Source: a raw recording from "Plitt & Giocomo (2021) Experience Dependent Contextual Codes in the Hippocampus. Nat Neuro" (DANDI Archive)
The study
Head-fixed mice run virtual linear tracks whose appearance blends between two extremes (morph 0 and 1), during two-photon imaging of hippocampal CA1 through an implanted cannula. It asks how prior experience shapes the way CA1 represents position and context. Rare morph mice trained largely on the extremes; frequent morph mice saw all morphs equally.

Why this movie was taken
One excerpt among many sessions, not chosen for its content. Awake male rare morph mouse R3 (CaMKII-cre) runs for rewards. GCaMP6f in excitatory neurons of the pyramidal layer brightens as calcium rises with firing. Left: fluorescence. Right: same field, rise above each pixel's clip median divided by local noise; bright spots are active cells, fine speckle is noise. Laps: 114 (morph 1) ends 0.5 s; 115 (morph 0) 2.8-18.6 s; 116 (morph 0) 20.5-35.1 s; 117 (morph 0.5) from 37.2 s. Rewards: 11.6 and 27.2 s. Licking: 8.2-15.1, 25.9-31.1 s. Mean speed is near zero around 12-14 and 26-30 s, and otherwise mostly 15-60 cm/s. 140 frames, about 0.32 s apart, 0-44.95 s; five raw frames averaged, rigidly aligned, smoothed over neighbouring frames, so fast events are blurred. Scale not recorded; orientation may be rotated or mirrored.

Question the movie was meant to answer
Which cells become active, when, and how does activity relate to position, running, reward and track appearance?

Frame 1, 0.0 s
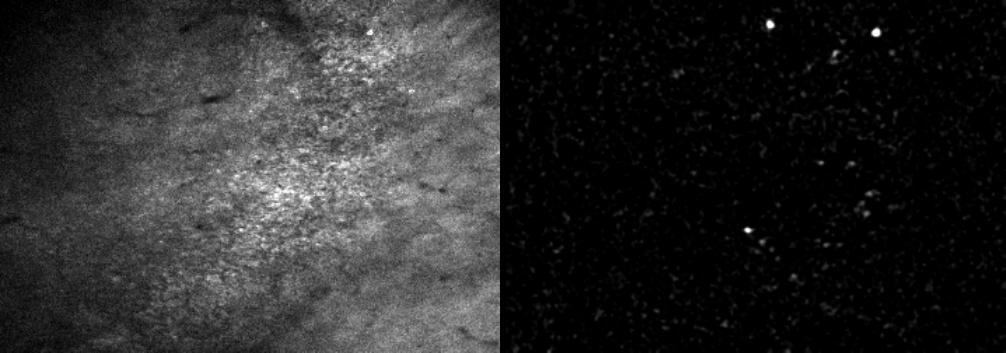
The CA1 pyramidal layer is in a sparse firing state here, as the mouse finishes lap 114 on the morph 1 track. Only three cells stand well above their own baseline: two far apart near one edge of the field and one within the central part of the layer. A few fainter neighbours barely exceed noise, while hundreds of other cells stay near baseline. The densely packed somata form a grainy diagonal band, probably because the flat imaging plane cuts a curved layer obliquely. The smoother flanks are likely neuropil of dendrites and axons, and the dark slits are probably blood vessels.

In CA1 generally, pyramidal cells integrate CA3 and entorhinal input under strong inhibition, so few fire at any one place. Place cells fire in restricted stretches of track, neighbours in tissue need not share fields, and a change of context can remap them. Spikes admit calcium, which brightens GCaMP6f and then decays over hundreds of milliseconds, so these three cells may have fired slightly earlier along the track.

The three could be end-of-track place cells, but one moment cannot show that. The coming laps test it: two at morph 0 allow a repeat, then an ambiguous morph 0.5 lap asks which map this rare morph mouse, trained largely on extremes, recalls.

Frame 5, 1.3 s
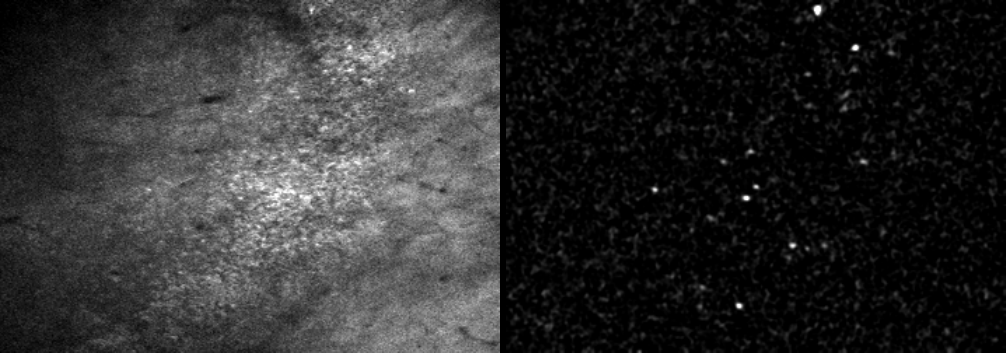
The active set turns over as the mouse leaves lap 114 and enters the gap before lap 115. The three bright cells hold through 0.3 s, then all lose their strong signal by 0.6 s. Over the next 0.7 s a different, still sparse set appears: a cell at the edge of the field, one in the central layer and one farther along the band stay bright through 1.0 and 1.3 s, while others show for only a frame or two.

One reading is that drive to end-of-track cells stopped when the virtual scene ended, their GCaMP6f signal decayed, and cells responding to the between-lap period or movement took over. The speed of the swap fits decay: the brightest of the three falls from about 80% above baseline to 17% by 0.6 s and 6% by 1.0 s. Somata and vessels stay equally sharp, so a change of focal depth is not needed. The denser speckle follows a rise of about 3% in fluorescence across the whole field, perhaps from neuropil. Recurrence at the next lap ends would favour a neural response.

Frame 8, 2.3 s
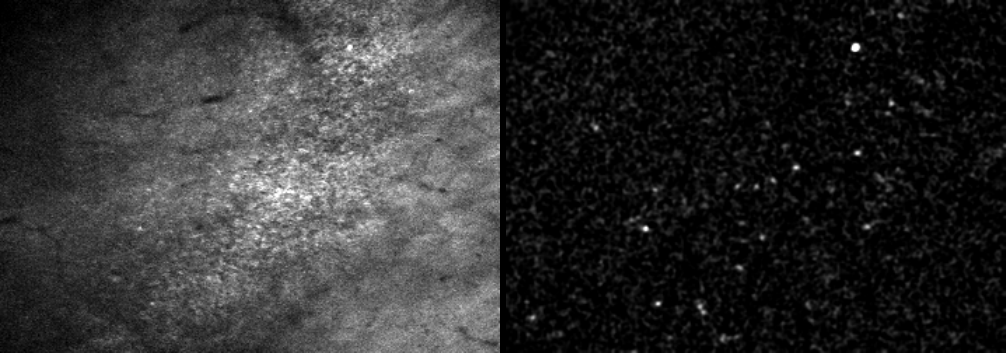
CA1 keeps handing activity from cell to cell in the gap between laps, so firing does not stop when the track is absent. The edge cell and the central cell from the last note fade between 1.3 and 1.9 s. A cell on the flank of the band peaks at 1.6-1.9 s and is nearly gone by 2.3 s, while a near neighbour appears at 1.9 s and strengthens. One cell near the upper end of the layer brightens until 1.9 s and stays close to that peak at 2.3 s, about 50% above baseline and obvious even in raw fluorescence, which suggests repeated spiking rather than one burst.

These staggered rises and falls fit separate calcium transients, and the fine structure of the field stays equally sharp, so drift in focus is not needed to explain them. The mouse runs on through the gap at about 36-56 cm/s, so the cells may be driven by self-motion, elapsed time or expectation of the next lap. The gap before lap 116 will test whether the order repeats.

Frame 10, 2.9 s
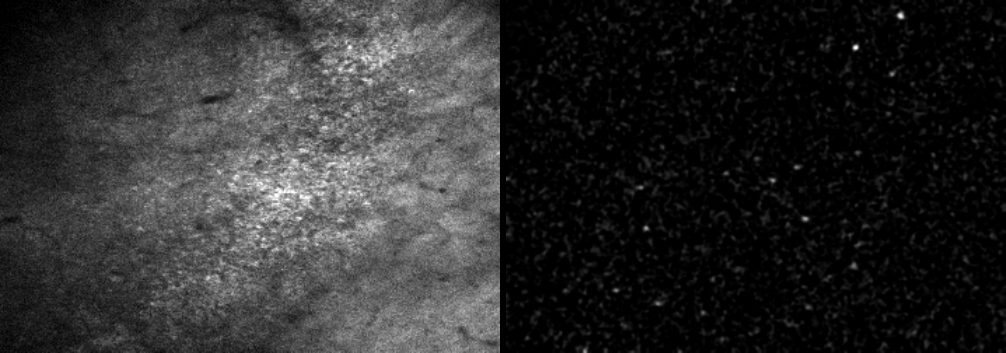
The cells active in the gap are falling quiet as lap 115 (morph 0) begins, and a few others are taking over. The strong cell near the upper end of the layer dims stepwise at 2.6 and 2.9 s and no longer stands out in raw fluorescence. Its spiking has probably slowed or stopped, leaving GCaMP6f to decay as calcium is cleared. Several weaker cells along the band and its flank fade over the same 0.6 s.

Meanwhile, a cell closer to the upper edge climbs from faint to the brightest in the field, and one in the central layer appears by 2.6 s and persists. Both rises begin before the track starts at 2.8 s, although smoothing between frames blurs that order. They could reflect the end of the gap, running, or an early start-of-track response. Vessels look largely unchanged, so opposite changes in nearby cells favour real firing over focal drift. Activity at the start of lap 116, also morph 0, will test a place-linked response.

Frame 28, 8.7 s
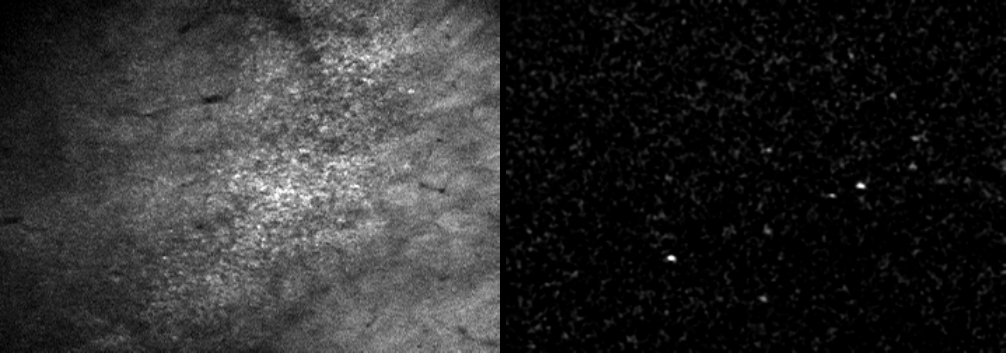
CA1 passes activity through a succession of small, scattered cell groups as the mouse runs the first part of lap 115 (morph 0). The two brightest cells from the start of the lap are silent by 3.9 s. By then two others, one central and one farther along the band, stand out even in raw fluorescence. The strong cells then change almost completely about every second, and each group holds only a few. Successive active cells lie in different parts of the layer, with no sign of a wave sweeping across the tissue.

This turnover is what place cells with short, offset fields would produce, but elapsed time or running could also drive it. One pass cannot separate them. Several cells are strong together at 7.8 s, just before licking begins at 8.2 s, and have faded by 8.7 s. Two different cells are strong then, one close to a cell that had just been active. Activity here is probably tied to approach or anticipation at most, since reward comes only at 11.6 s. Lap 116 can test whether these cells recur.

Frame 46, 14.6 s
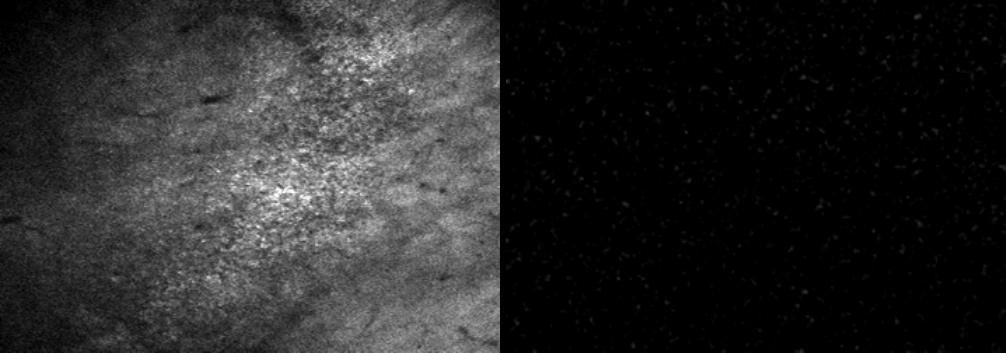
CA1 activity builds while the mouse licks before reward, then collapses around delivery and the stop. The flank cell already strong at 8.7 s stays bright through 10.7 s, and at least four scattered cells join it by 9.7 s. Two of these persist at 10.7 s, when another flank cell becomes the brightest, visible even in raw fluorescence. Several hold for one to two seconds, longer than the earlier turnover; slowing would keep the mouse in each place field longer, but reward anticipation or licking could also sustain firing.

By reward at 11.6 s only a residue of that late flank cell and a few weak cells remain, and by 12.6 s the layer is nearly silent. The silence is broken once: two cells give brief transients between 12.9 and 13.6 s while speed is near zero. By 13.9-14.6 s none is active and fluorescence across the whole field is about 4% below its usual level, so neuropil input has probably fallen too. Licking lasts until 15.1 s, so it is not enough to sustain the cells. Vessels and somata stay as sharp as during running, so the quiet is not a loss of focus. In CA1 generally, place firing weakens at rest, though brief ripple bursts could escape detection here. The stop on lap 116 will test this pattern.

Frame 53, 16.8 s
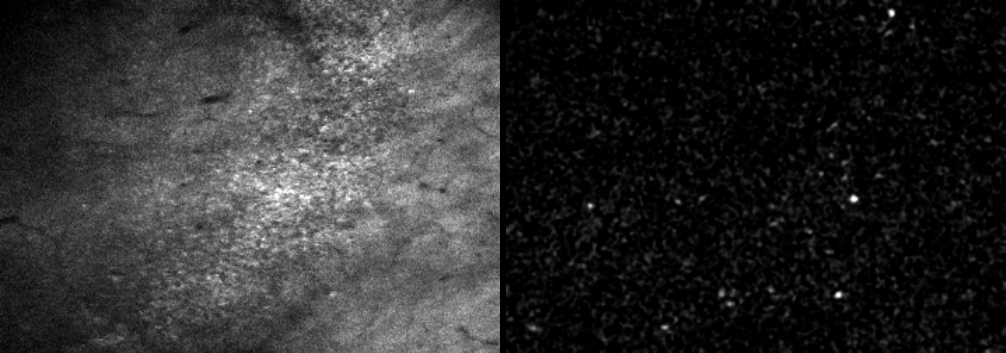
CA1 resumes its sparse, cell-by-cell turnover as the mouse leaves the reward stop and licking ends. One cell near the upper end of the layer rises faintly at 14.9 s and is strong by 15.2 s, joined by a central cell. That cell's near neighbour peaks by 15.5 s and outlasts it, fading only around 16.5 s. A cell lower in the band dominates at 16.2-16.5 s and is largely gone by 16.8 s, as a flank cell keeps rising and two others brighten, one at the upper end.

This restart probably reflects a return to the running state, in which theta-paced input generally supports place firing, with cells handing over as the mouse crosses the last part of the track. Position, speed and the end of licking change together, so they cannot yet be separated. Fine structure softens by only about 5% for two frames around 16 s as movement begins and is back to normal by 16.8 s, while the staggered rises continue throughout, so they are separate firing. The denser speckle at 16.8 s follows a whole-field rise in fluorescence of a few percent, perhaps neuropil activity returning with running.

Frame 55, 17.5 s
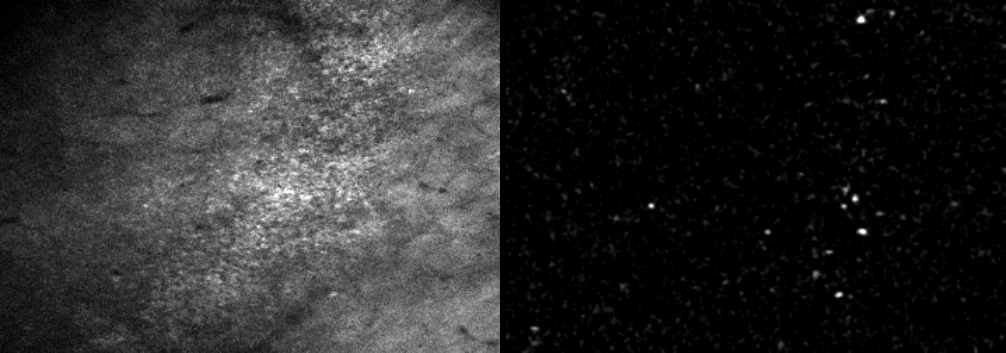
CA1 hands activity over gradually as the mouse nears the end of lap 115, with outgoing and incoming cells overlapping. At the upper end of the layer, one cell is still strong at 17.1 s but almost gone by 17.5 s, while a nearby cell appears at 17.1 s and replaces it. Lower down, a flank cell peaks at 17.1 s, visible even in raw fluorescence, then weakens as a cell beside the central group climbs from faint to strong. Another central cell stays active throughout, dimming only slightly, and a distant cell on the opposite flank appears only at 17.5 s.

These offsets suit place cells with overlapping fields late on the track, now without licking, though speed or time since reward could also order them. Several active cells lie fairly close together, but their different timing argues against one shared drive. Background speckle thins because fluorescence across the whole field falls by about 3%; fine structure changes by no more than that, so the loss of the upper cell mostly reflects the end of its firing.

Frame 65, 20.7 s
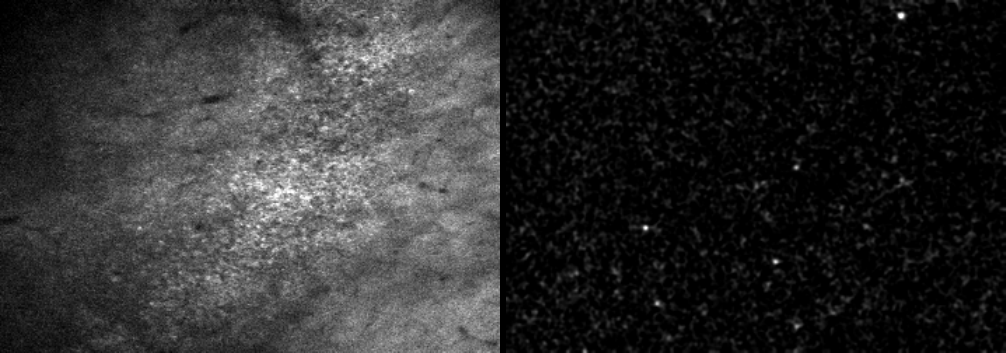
CA1 keeps firing sparsely across the end of lap 115, the gap, and the first moments of lap 116 (again morph 0), with a different set of cells in each phase. The late-track cells lose their strong signal by 18.1 s, before the lap ends at 18.6 s, and three scattered replacements hold through 18.4 s. In the gap, a central cell is strong from 19.1 s and weakens by 20.0 s, while a near neighbour outlasts it and several others strengthen.

Part of this sequence is a repeat. The strong central gap cell lies where a cell fired in the previous gap, and the flank cell that carries over into the lap at 20.7 s lies exactly where one carried over into lap 115. The cell near the upper edge, now the brightest, sits at the same spot as the one that lit at the start of lap 115, so it is probably one start-of-track cell. The earlier gap's prominent upper-end cell stays silent, so the gap sequence recurs only in part, perhaps because the first gap followed a morph 1 lap and this one a morph 0 lap. Recurrence of several cells in order favours neural drive over chance or drift.

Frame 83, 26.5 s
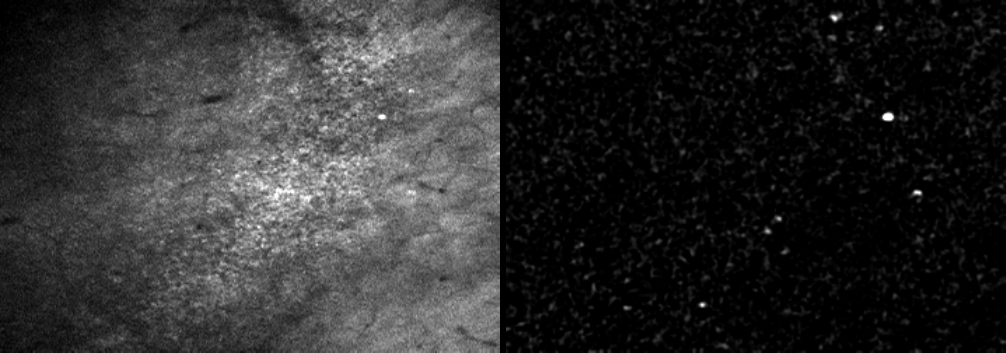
CA1 replays the cell sequence of lap 115 as the mouse runs the first part of lap 116 (morph 0). Of 42 cells seen over the first 245 cm of lap 115, 13 are active again at the same spot in the tissue and within about 40 cm on the track; random displacement of the spots would give fewer than one. The start cell is silent by 21.7 s, a central cell follows until 22.6 s as it did on lap 115, the upper-end cells hand over, and a near neighbour of that central cell is the brightest by 25.5 s. This order is what place cells predict. The two laps advanced at similar speeds, so time since the lap began remains an alternative.

As the mouse slows, the repetition breaks down. Licking begins at 25.9 s, when one flank cell, only flickering at 24.3-24.6 s, becomes strong and another goes from undetected to outstanding even in raw fluorescence, almost doubling its brightness by 26.2 s. None of the 14 cells active before the lap 115 reward joins them, so licking and anticipation alone do not recruit a fixed group. The stopping place differs between the laps and could be what selects them.

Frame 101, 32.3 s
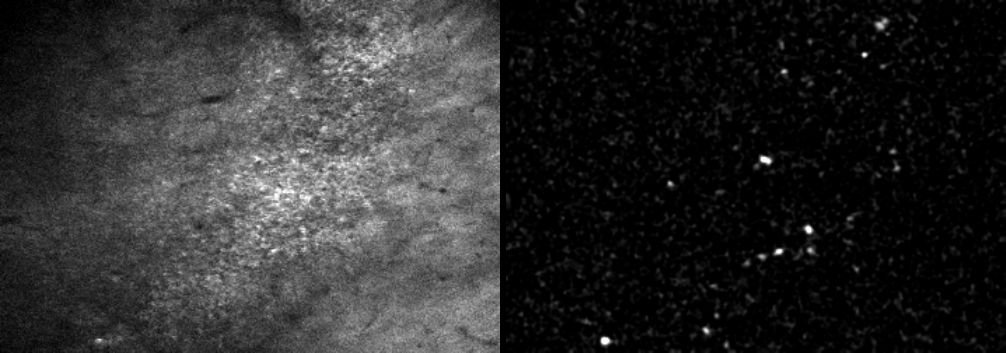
CA1 falls nearly silent around reward on lap 116 and recruits cells again once the mouse moves off, repeating the lap 115 pattern. The outstanding burst cell holds until 26.5 s, drops to about two thirds by 26.8 s and to a residue by 27.5 s. Its firing therefore probably ends before reward at 27.2 s, while licking continues, so neither reward nor licking sustains it; anticipation or a brief burst fits better.

The quiet is not complete. A flank cell is bright from 27.8 to 28.5 s, a near neighbour replaces it until 29.4 s, and single cells farther down the flank side follow around 30.4 and 31.4 s. These could be rest-related or reward-zone cells, but none matches a cell active in the first stop. Ripple bursts would be too brief to identify here.

By 32.3 s, with licking over and running resumed, about ten scattered cells are active, one at the lower end visible even in raw fluorescence. At least two lie where cells fired as the mouse left the first reward, although the two stops were some 45 cm apart, so leaving reward or starting to run may drive them. In CA1, some cells are known to follow reward when it moves (PMC12229899). Sharpness barely changes between stop and run, so focus does not create the contrast.

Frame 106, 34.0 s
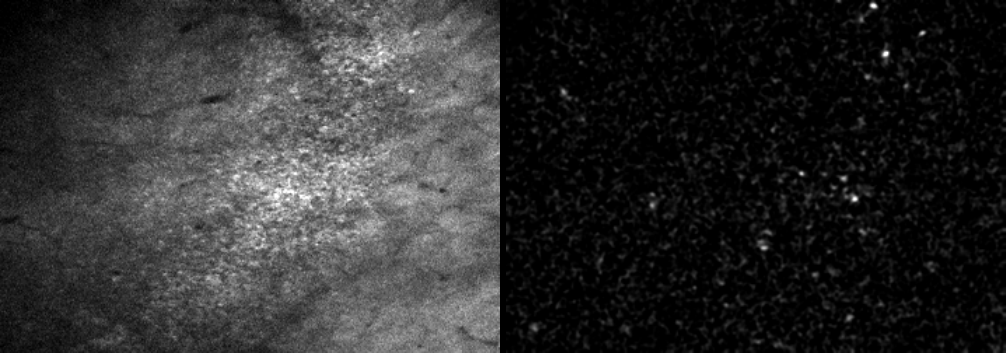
CA1 hands activity to a new set of cells as the mouse runs the last part of lap 116 (morph 0), with outgoing and incoming signals overlapping. The lower-end cell weakens at 32.7 s and is gone by 33.0 s. A central cell outlasts it, strongest around 32.7-33.0 s, then fades over roughly 0.6 s, as expected when spiking stops and GCaMP6f decays. Two cells below it dim by 33.0 s and are nearly lost by 33.3 s, when a near neighbour flickers briefly.

Two cells on the flank side of the central layer and two at the upper end emerge by 33.3 s and peak about 33.6 s. By 34.0 s one of the flank-side cells is almost gone, while the others persist.

These offsets suit successive late-track place fields. One of the flank-side cells lies at the spot of the central cell that stayed active near the end of lap 115, and it fires at nearly the same position, about 370-380 cm. Because the mouse had stopped at different places on the two laps, this recurrence fits track position better than distance from the stop, though speed could still contribute. The main vessels hold steady, so the stepwise fades are probably mostly neural.

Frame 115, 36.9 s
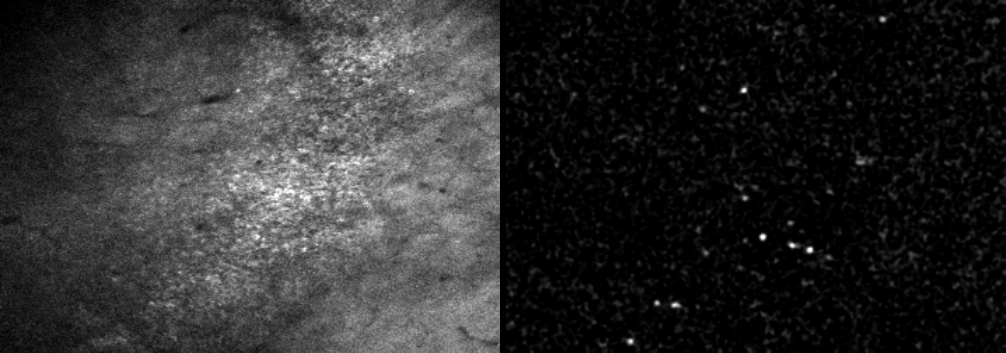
CA1 carries sparse firing from the end of lap 116 into the gap, so losing the track does not reset every cell. The upper-end cells fade by 34.3 s as a lower-band cell brightens. By 34.9 s it and a neighbour stand out even in raw fluorescence, but by 35.6 s only the neighbour remains, weaker. That neighbour and several weaker cells sit where cells fired just before the end of lap 115, about 440 cm along the track, so they are probably the same late-track cells, with the residue partly GCaMP6f decay.

A flank cell already active at 34.9 s, before the lap ends at 35.1 s, strengthens by 35.6 s, dims at 36.2 s and is gone by 36.9 s. A cell at that spot also crossed the end of lap 115. Its drive probably outlasts the scene, through self-motion or elapsed time. Meanwhile three neighbouring central cells climb from faint at 35.9 s, one peaking earlier than the others. Lower-end cells are also active by 36.9 s.

The central recruitment repeats part of the last gap, cell for cell. Because it precedes lap 117 (37.2 s), it cannot be recall triggered by the morph 0.5 scene. Sharpness changes by only about 2%, and the staggered rises favour neural firing.

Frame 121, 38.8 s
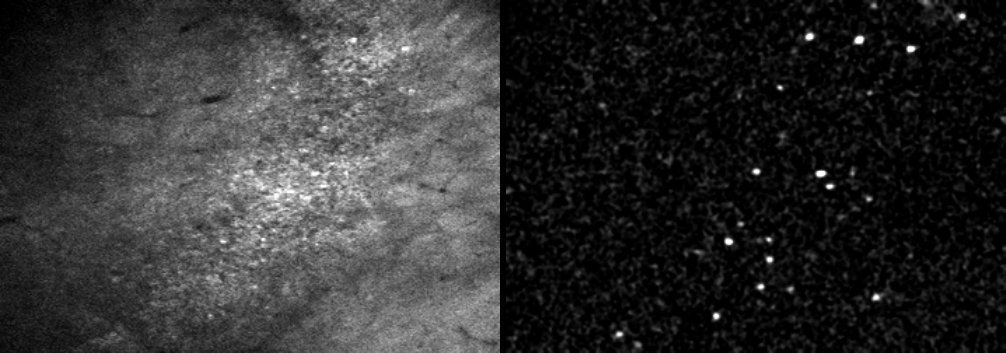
CA1 moves from gap activity into the ambiguous morph 0.5 track, first by handing over between cells and then by recruiting a larger group. The central gap cells fade by 37.5 s, while a lower-band cell, already weakly active before the lap, peaks at 37.2-37.5 s and is lost by 38.2 s. It and one lower central cell sit where cells fired at the start of lap 116, so a little of the lap-start activity carries over. The start cell shared by both morph 0 laps, however, stays silent. A cell near the upper edge is bright at 37.2-37.8 s and nearly gone by 38.2 s, but it lies several cell widths away and is a different cell.

Two central cells hold through 38.5 s, then weaken as a close neighbour of each takes over, which argues for separate firing. By 38.8 s over a dozen cells are strongly active, more than at any earlier moment, including upper-end cells that climb within 0.3-0.6 s, two of them obvious in raw fluorescence. Faster running cannot explain this, because the mouse averages only about 26 cm/s here, slower than at either morph 0 start. Focus is unchanged too. Clustered place fields, a response to the unusual scene, or mixed recall could.

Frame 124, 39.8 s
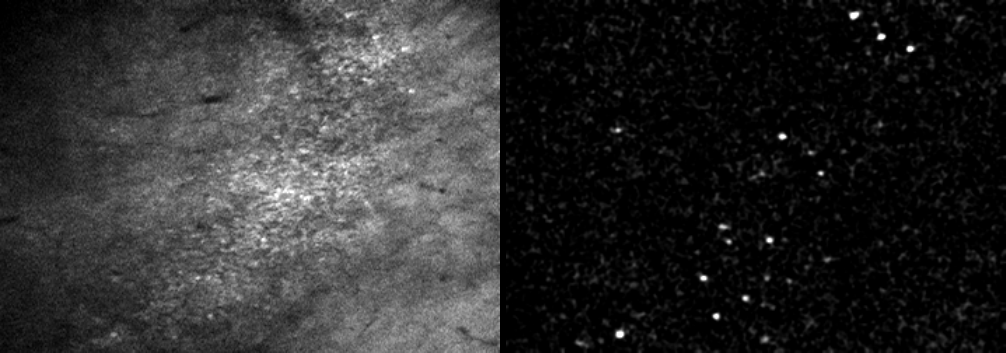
CA1 keeps its larger active group during early lap 117 (morph 0.5), but replaces much of it within a second. Two of the upper-end cells hold at 39.1 s, drop to faint by 39.5 s and are gone by 39.8 s, while a third beside them stays strong throughout. Two new upper-end cells take their place, one faint at 39.5 s and the other going from undetected to bright by 39.8 s. In the central layer, one cell stays strong until 39.5 s and then fades, while another rises at 39.1 s and holds. The lower-end cell strengthens as two lower-band cells emerge.

About ten cells remain clearly active with sharpness unchanged, so refocusing does not explain the expansion. Close neighbours differ in timing, which fits place fields of different lengths and offsets as the mouse advances, slowly, through roughly the first 35-55 cm. On this stretch of the track the morph 0 laps recruited other cells: the sequence that repeated between laps 115 and 116 is absent. CA1 is therefore not simply recalling the morph 0 map here. Whether it uses the morph 1 map or one of its own cannot be told, because the clip holds almost no morph 1 running.

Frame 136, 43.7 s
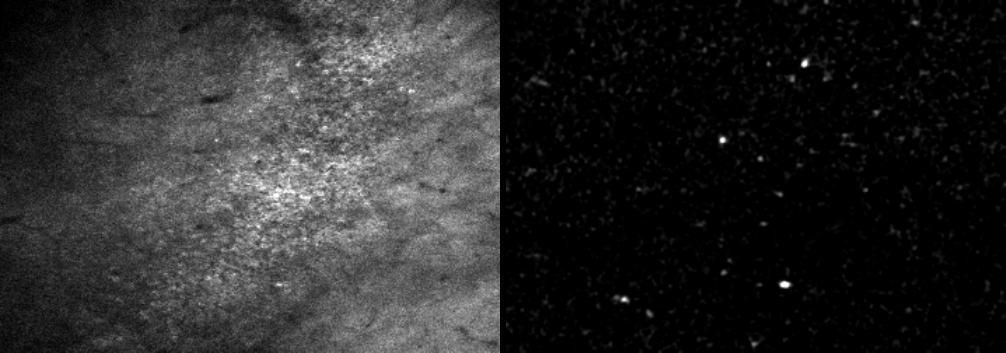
CA1 returns to sparse firing on the morph 0.5 lap: the strongly active group shrinks from ten or more cells to about five by 40.4 s. The group shrinks as running speeds up, from a mean of about 26 to 49 cm/s, so a running drive does not explain its size. Clustered place fields near the start, or a brief response to the ambiguous scene, fit better.

Handover then resumes. One central cell strengthens by 40.4 s, weakens at 41.1 s and is lost by 41.7 s, when a near neighbour is strong. That neighbour stays bright at 42.4 s, even in raw fluorescence, probably from repeated spiking, then fades to a residue at 43.0 s as GCaMP6f decays. At 43.7 s a flank-side cell, faint 0.6 s earlier, becomes the brightest, joined by two cells farther up the layer. A cell at its spot also fired near 180 cm on both morph 0 laps, against about 225 cm now, so it may be one of the few shared cells.

Overlap with the morph 0 laps stays at chance: one or two cells recur at the same spot and position, compared with 13 between the two morph 0 laps. The mouse has not yet reached where licking began on those laps, so licking cannot explain this activity.

